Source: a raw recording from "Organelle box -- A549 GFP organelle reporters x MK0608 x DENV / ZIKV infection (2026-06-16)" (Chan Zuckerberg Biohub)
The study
Live human A549 lung adenocarcinoma cells carry one GFP organelle marker and one mCherry virus reporter. Wells combine no virus or a matching flavivirus with MK-0608, an inhibitor of viral genome replication, or DMSO vehicle.

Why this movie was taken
It is one of 16 fields of well D4 (Zika virus plus 30 uM MK-0608), to compare with Zika plus DMSO (C4), uninfected plus DMSO (A4) and uninfected plus MK-0608 (B4). Nobody chose it for what it shows. Top left: GFP-SEC61B, endoplasmic reticulum. Top right: label-free phase, one plane. Bottom left: mCherry pAL17, a ZIKV translocation sensor; from general knowledge, such sensors are anchored in the ER and enter the nucleus if the viral protease cuts them. Bottom right: merge, GFP green, mCherry magenta. Four frames at 0, 6, 12, 18 h after the first; filming began a few hours after virus was added, dose not given. Spinning-disk confocal, 0.353 µm per pixel. GFP is a maximum projection that may miss part of the cell depth. Gamma 0.7, fixed contrast; bright parts can saturate. No bleaching, drift or focus correction. Cells may move, divide or detach unseen between frames; fields may overlap.

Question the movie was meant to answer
Do the sensor's location and the ER marker's appearance change over 18 h in virus-exposed, drug-treated cells, and if so in which cells and when?

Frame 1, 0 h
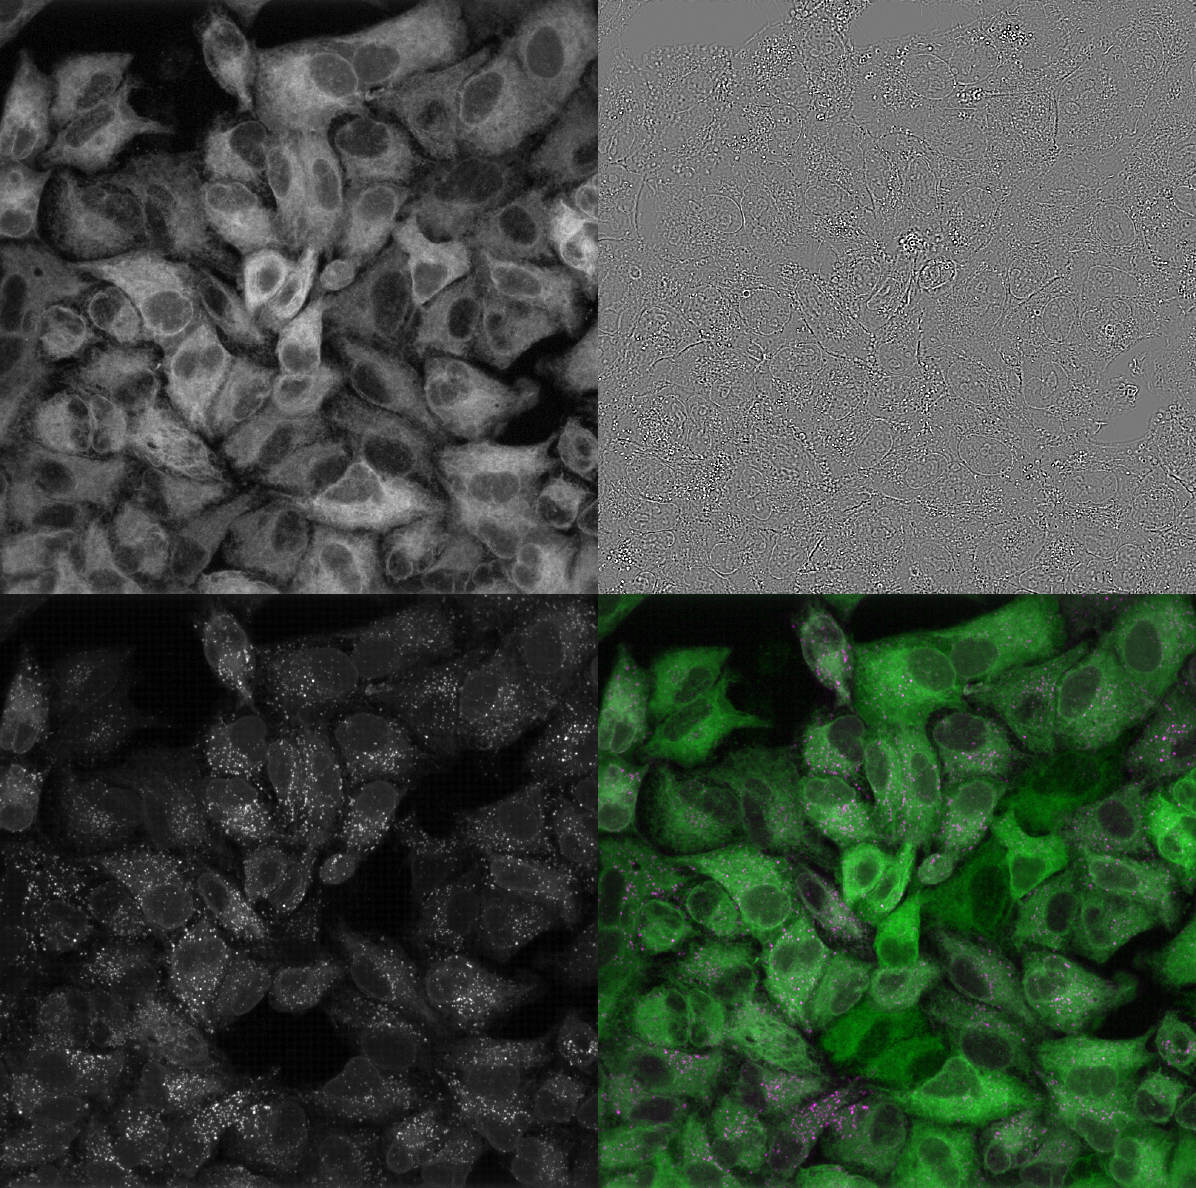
These A549 cells carry GFP on SEC61B, a subunit of the ER translocon, so the marker traces the nuclear envelope and the sheets and tubules continuous with it. Zika uses this same membrane: its polyprotein is made and cut there by host proteases and viral NS2B-NS3, and its RNA is copied in ER invaginations. The mCherry sensor should stay ER-anchored until that protease releases it to the nucleus. MK-0608, a nucleoside analogue, blocks the viral polymerase. Incoming genomes could still be translated, but without amplification there should be little protease, so the test is whether sensor and ER stay at rest.

A few hours after virus addition, the cells look uncleaved. Their sensor lies in a faint cytoplasmic and nuclear-rim haze plus many puncta, and no nucleus clearly outshines its cytoplasm; the weak signal over some nuclei also occurs in uninfected wells. The puncta are probably lysosomes holding acid-resistant mCherry, or sensor aggregates. SEC61B fills the cytoplasm around dark nuclei, without an obvious widespread juxtanuclear mass. Several nuclei are already indented or lobed, as in uninfected wells, so that shape alone does not mark infection. Several SEC61B-positive cells have almost no sensor and can report infection only through their ER. This is not a pre-infection baseline, and nothing here shows which cells took up virus.

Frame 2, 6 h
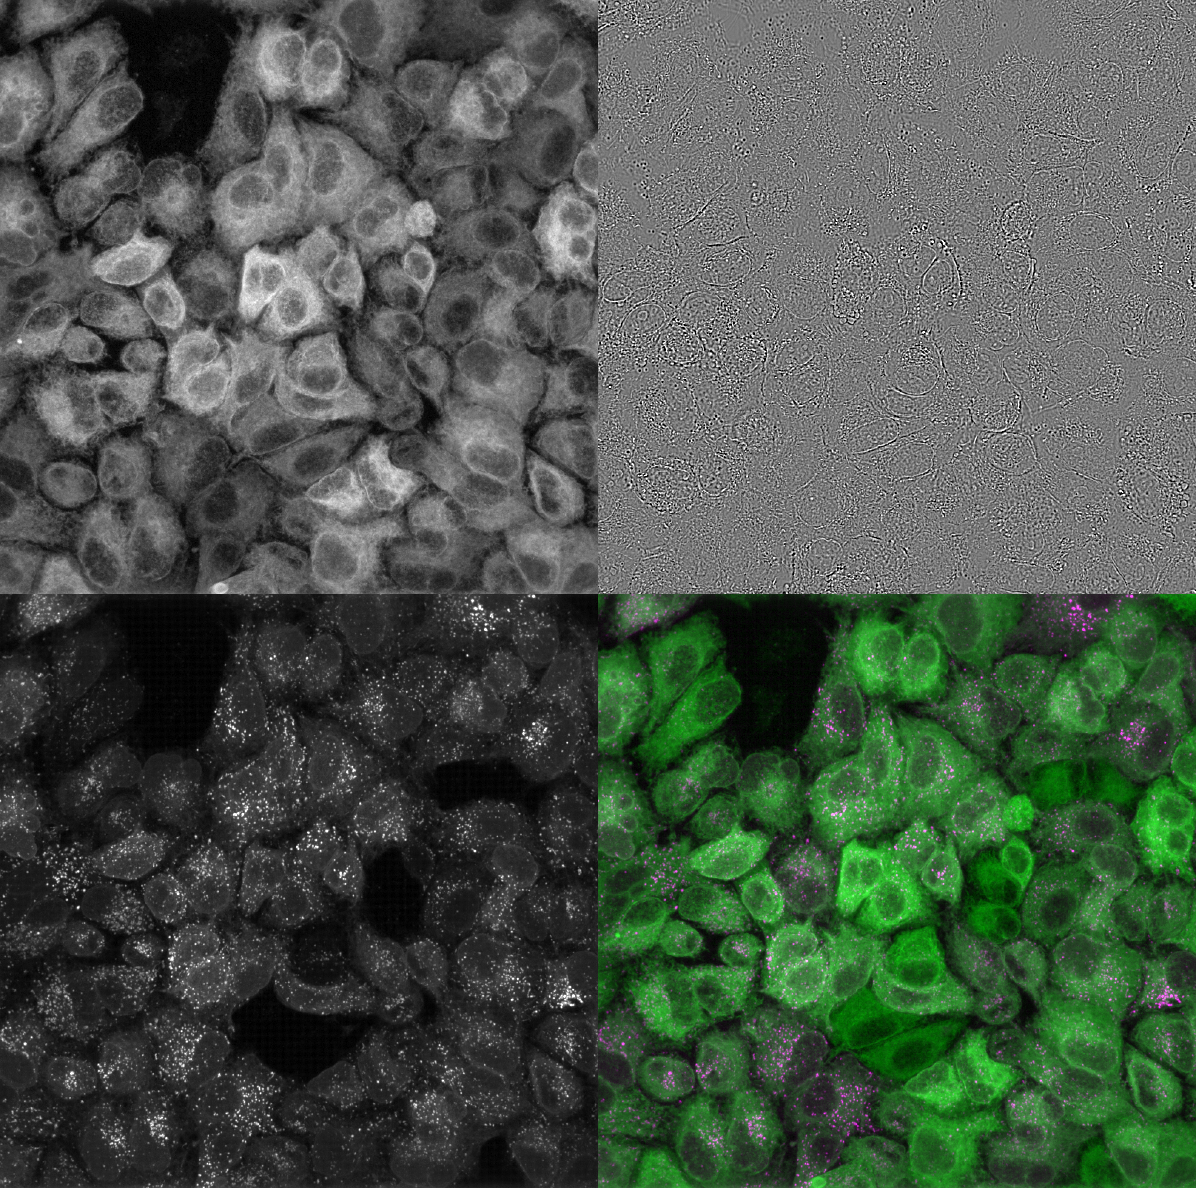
Over these 6 h the culture keeps growing and rearranging, with no clear sign of viral protease activity. The sensor still sits in puncta, cytoplasmic haze and nuclear rims, and no nucleus clearly outshines its surrounding cytoplasm. Weak signal over some nuclei remains ambiguous, since ER above or below could contribute.

The puncta are brighter, but so is the whole cell layer: the field's median sensor and SEC61B signals both rise by roughly 40%, and uninfected wells brighten too. Growth, crowding and thicker cells therefore explain much of it, with turnover leaving mCherry in lysosomes a possible addition for the puncta. Clusters of puncta beside the nucleus are found in uninfected cells as well, and none of this requires cleavage.

Cells are more compact and crowded, and part of the open space on the right has filled. Where single sensor-poor cells lay, there are now small adjacent ones, probably daughters of unseen divisions. SEC61B still marks nuclear rims and spread cytoplasmic ER; its brighter cells probably reflect rounding or expression. One small, lumpy SEC61B-bright body could be a dying cell or fragment. This fits blocked replication, but equally unexposed cells or an early time.

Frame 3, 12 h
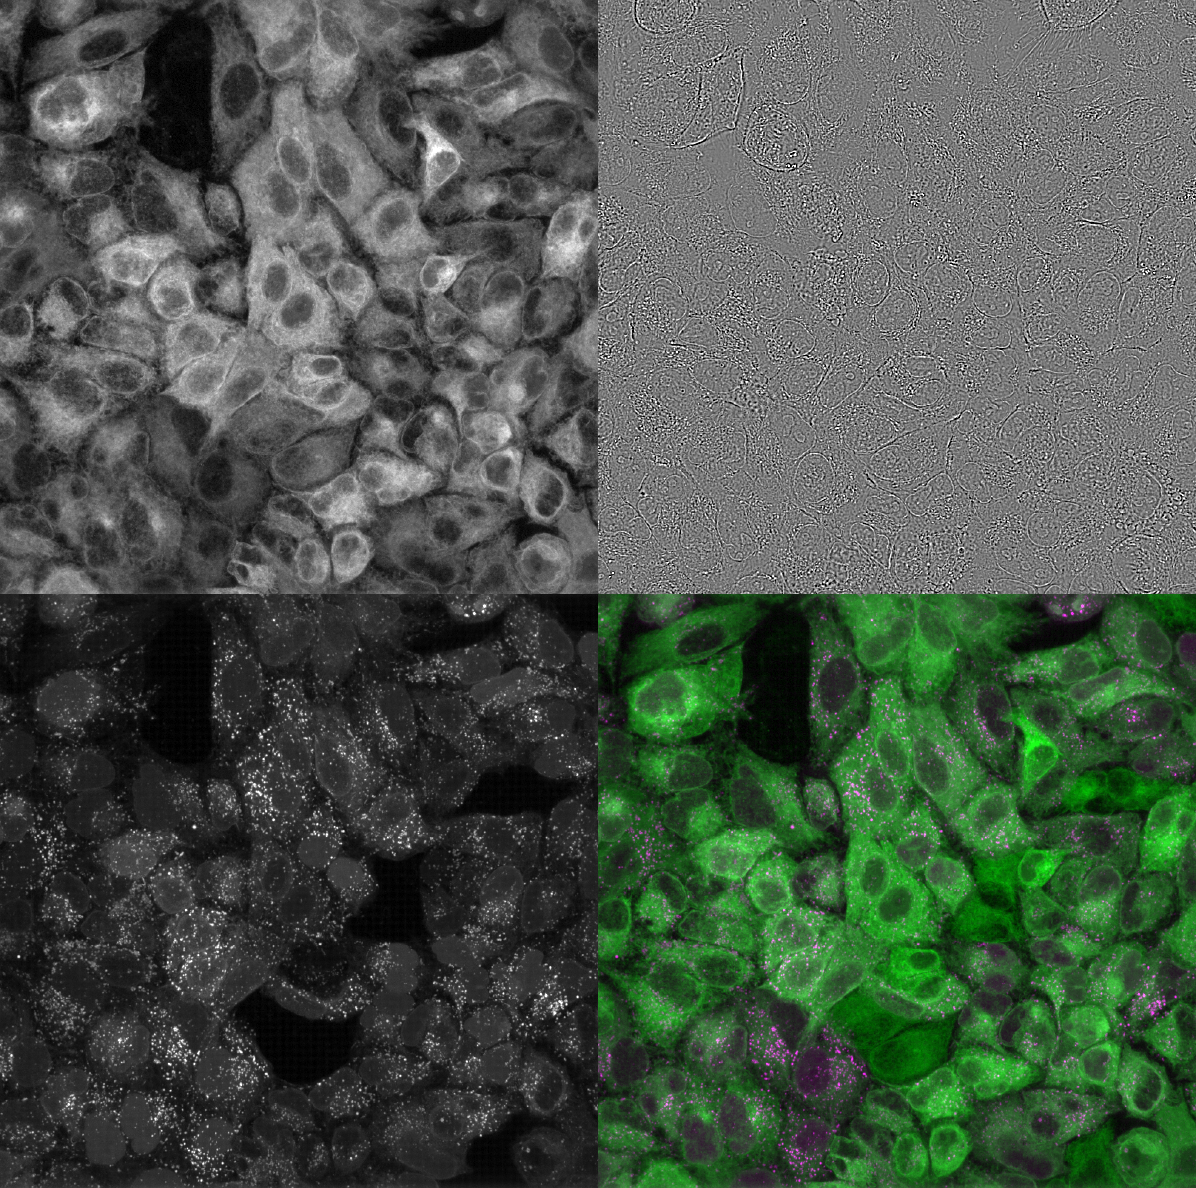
Viral protease now appears to be active in a subset of cells, despite MK-0608. Smooth sensor signal fills perhaps a dozen nuclei, mostly in the lower part of the field with a few elsewhere, and several stand out above their cytoplasm while SEC61B is low there. This makes overlying ER an unlikely source and fits NS2B-NS3 cutting the sensor from its ER anchor. Weaker haze over other nuclei also occurs in uninfected cells and does not count. Many cells, including a large central pair, keep dark nuclei and evenly spread ER, so the response is patchy.

A few cells also gather SEC61B into a bright patch beside the nucleus. In Zika infection elsewhere, the ER compacts this way into a replication compartment (PMC8699624); crowding or rounding could contribute, and an indented nucleus is common without virus.

Such late, uneven onset probably means some genomes were amplified, with the drug incomplete or delaying, though slow accumulation of protease from incoming RNA is possible. The 6 h reading that the field fits blocked replication no longer holds for these cells. Uninfected cells given the same drug show no comparable filled nuclei by this time, so drug-induced leakage of mCherry is an unlikely cause. Sensor-poor cells cannot show cleavage, and their ER still has no dense mass.

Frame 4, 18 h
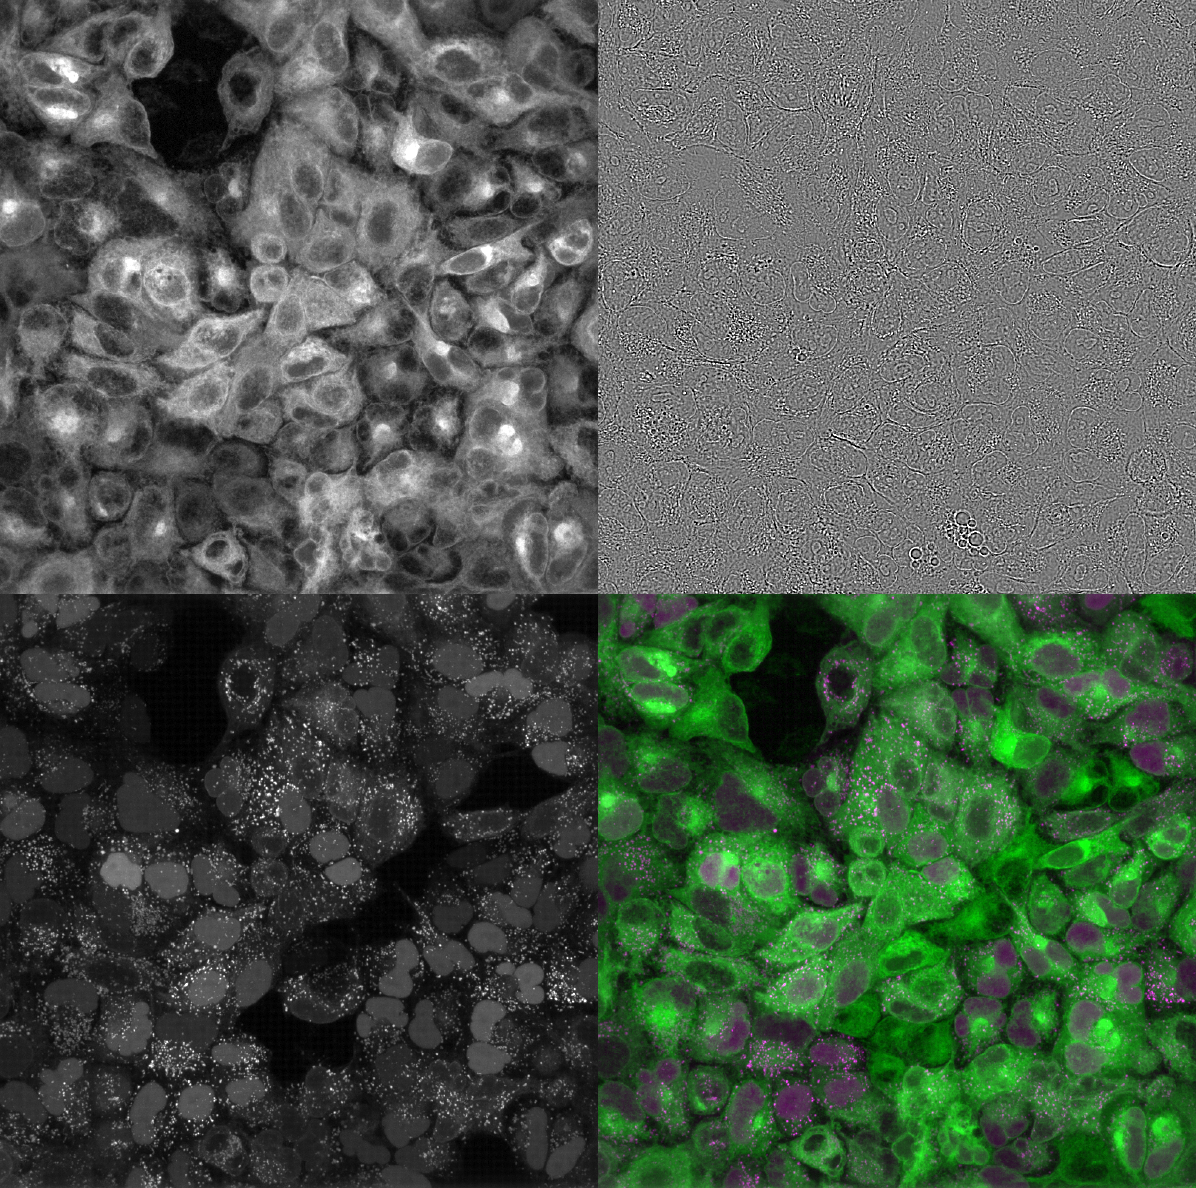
Zika protein production now appears widespread despite MK-0608. About 50 nuclei or more hold smooth sensor signal, often clearly above their cytoplasm, so cleavage has spread from the 12 h subset to probably most reporter-positive cells. Many cells have also packed SEC61B into a dense juxtanuclear mass, leaving the peripheral ER dimmer. Nuclei beside these masses are often indented, kidney-shaped or lobed, but such shapes were already present at 0 h and occur without virus; the dense mass is the new feature. At 12 h a subset had nuclear sensor while compact masses were few, suggesting that cleavage becomes detectable before ER remodelling peaks.

Uninfected cells given the same drug show neither filled nuclei nor such masses at this time. The pairing therefore fits viral protease plus ER gathered into replication compartments, implying genome amplification that the drug failed to stop. In two Zika fields without drug, both changes were already widespread one frame earlier, so the drug may have delayed infection by roughly 6 h. Some sensor-poor cells also form masses, so their ER suggests infection where the sensor cannot.

Several cells stay unconverted, including a large central group and one beside the gap with a dark nucleus ringed by puncta. Near the bottom, clustered round blebs or vacuoles overlie lumpy SEC61B, probably a dying cell.

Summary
SEC61B marks the ER, the membrane on which Zika makes its proteins and copies its RNA. The sensor, presumably ER-anchored, should release mCherry to the nucleus when viral NS2B-NS3 cuts it. MK-0608 should limit protease by blocking genome amplification. At 0 and 6 h the cells looked uncleaved: the sensor lay in puncta, haze and nuclear rims, SEC61B was spread through the cytoplasm, and the culture became more crowded. By 12 h a subset, mainly in the lower half, had smooth nuclear sensor, and a few cells had juxtanuclear SEC61B patches. By 18 h about 50 nuclei or more, probably most reporter-positive ones, held sensor, and many cells had packed ER into dense masses beside the nucleus. Together these changes fit productive viral protein synthesis and probably genome amplification that the drug did not fully stop. Some cells stayed unconverted, including one beside the gap; near the bottom, one cell or cluster probably was dying.

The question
Yes, both changed. Sensor location: no convincing nuclear signal at 0 or 6 h, a subset at 12 h, and probably most reporter-positive cells at 18 h. Clear onset in the first cells therefore fell between 6 and 12 h of filming. SEC61B changed in a few cells at 12 h and many at 18 h, including some sensor-poor cells; several large central cells still had spread ER at 18 h. Neither change appeared by 18 h in one uninfected field with DMSO and one with MK-0608, so virus, not drug or time in culture, is the likely cause. In two Zika plus DMSO fields some nuclei filled by 6 h and both changes were widespread by 12 h; a second drug-treated field matched this one. MK-0608 thus seems to have delayed infection by roughly one frame, about 6 h, without stopping it. This is one well per condition with differing cell density, so the delay is provisional. Six-hour gaps and cell movement prevent reliable single-cell timing. In Vero cells, 11 µM of this compound almost completely blocked Zika antigen (PMC4862633), so cell type, virus dose or the time of drug addition may explain the escape here.

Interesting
1. Nuclear sensor without an ER mass. Some nuclei fill while their ER remains spread, at 12 h and still at 18 h. Cleavage may need less viral protein than ER remodelling, or the sensor may simply be more sensitive. Moderate confidence at population level, low per cell. Test: image every 15 to 30 minutes, track cells, then stain NS3 and double-stranded RNA.

2. Nuclear shape is a poor infection marker here. In other Zika-infected cells the nucleus bends around the ER compartment, whose organisation depends on microtubules (PMC8699624). Here dense ER masses also lie beside bent nuclei at 18 h, but indented and lobed nuclei occur at 0 h and in uninfected wells, with ER in their hollows. The mass may settle in an existing hollow or deepen it. High confidence in the shared shapes, low in the cause. Test: 3D imaging with a lamin marker, comparing nuclear shape before and after conversion, and microtubule disruption after infection.

3. Puncta outlast cleavage. Many cells with nuclear sensor keep bright puncta, and uninfected wells have them too, so this pool may be mCherry in lysosomes, out of the protease's reach. High confidence in persistence, low in identity. Test: LysoTracker or LAMP1 colocalization, and a protease-resistant sensor.

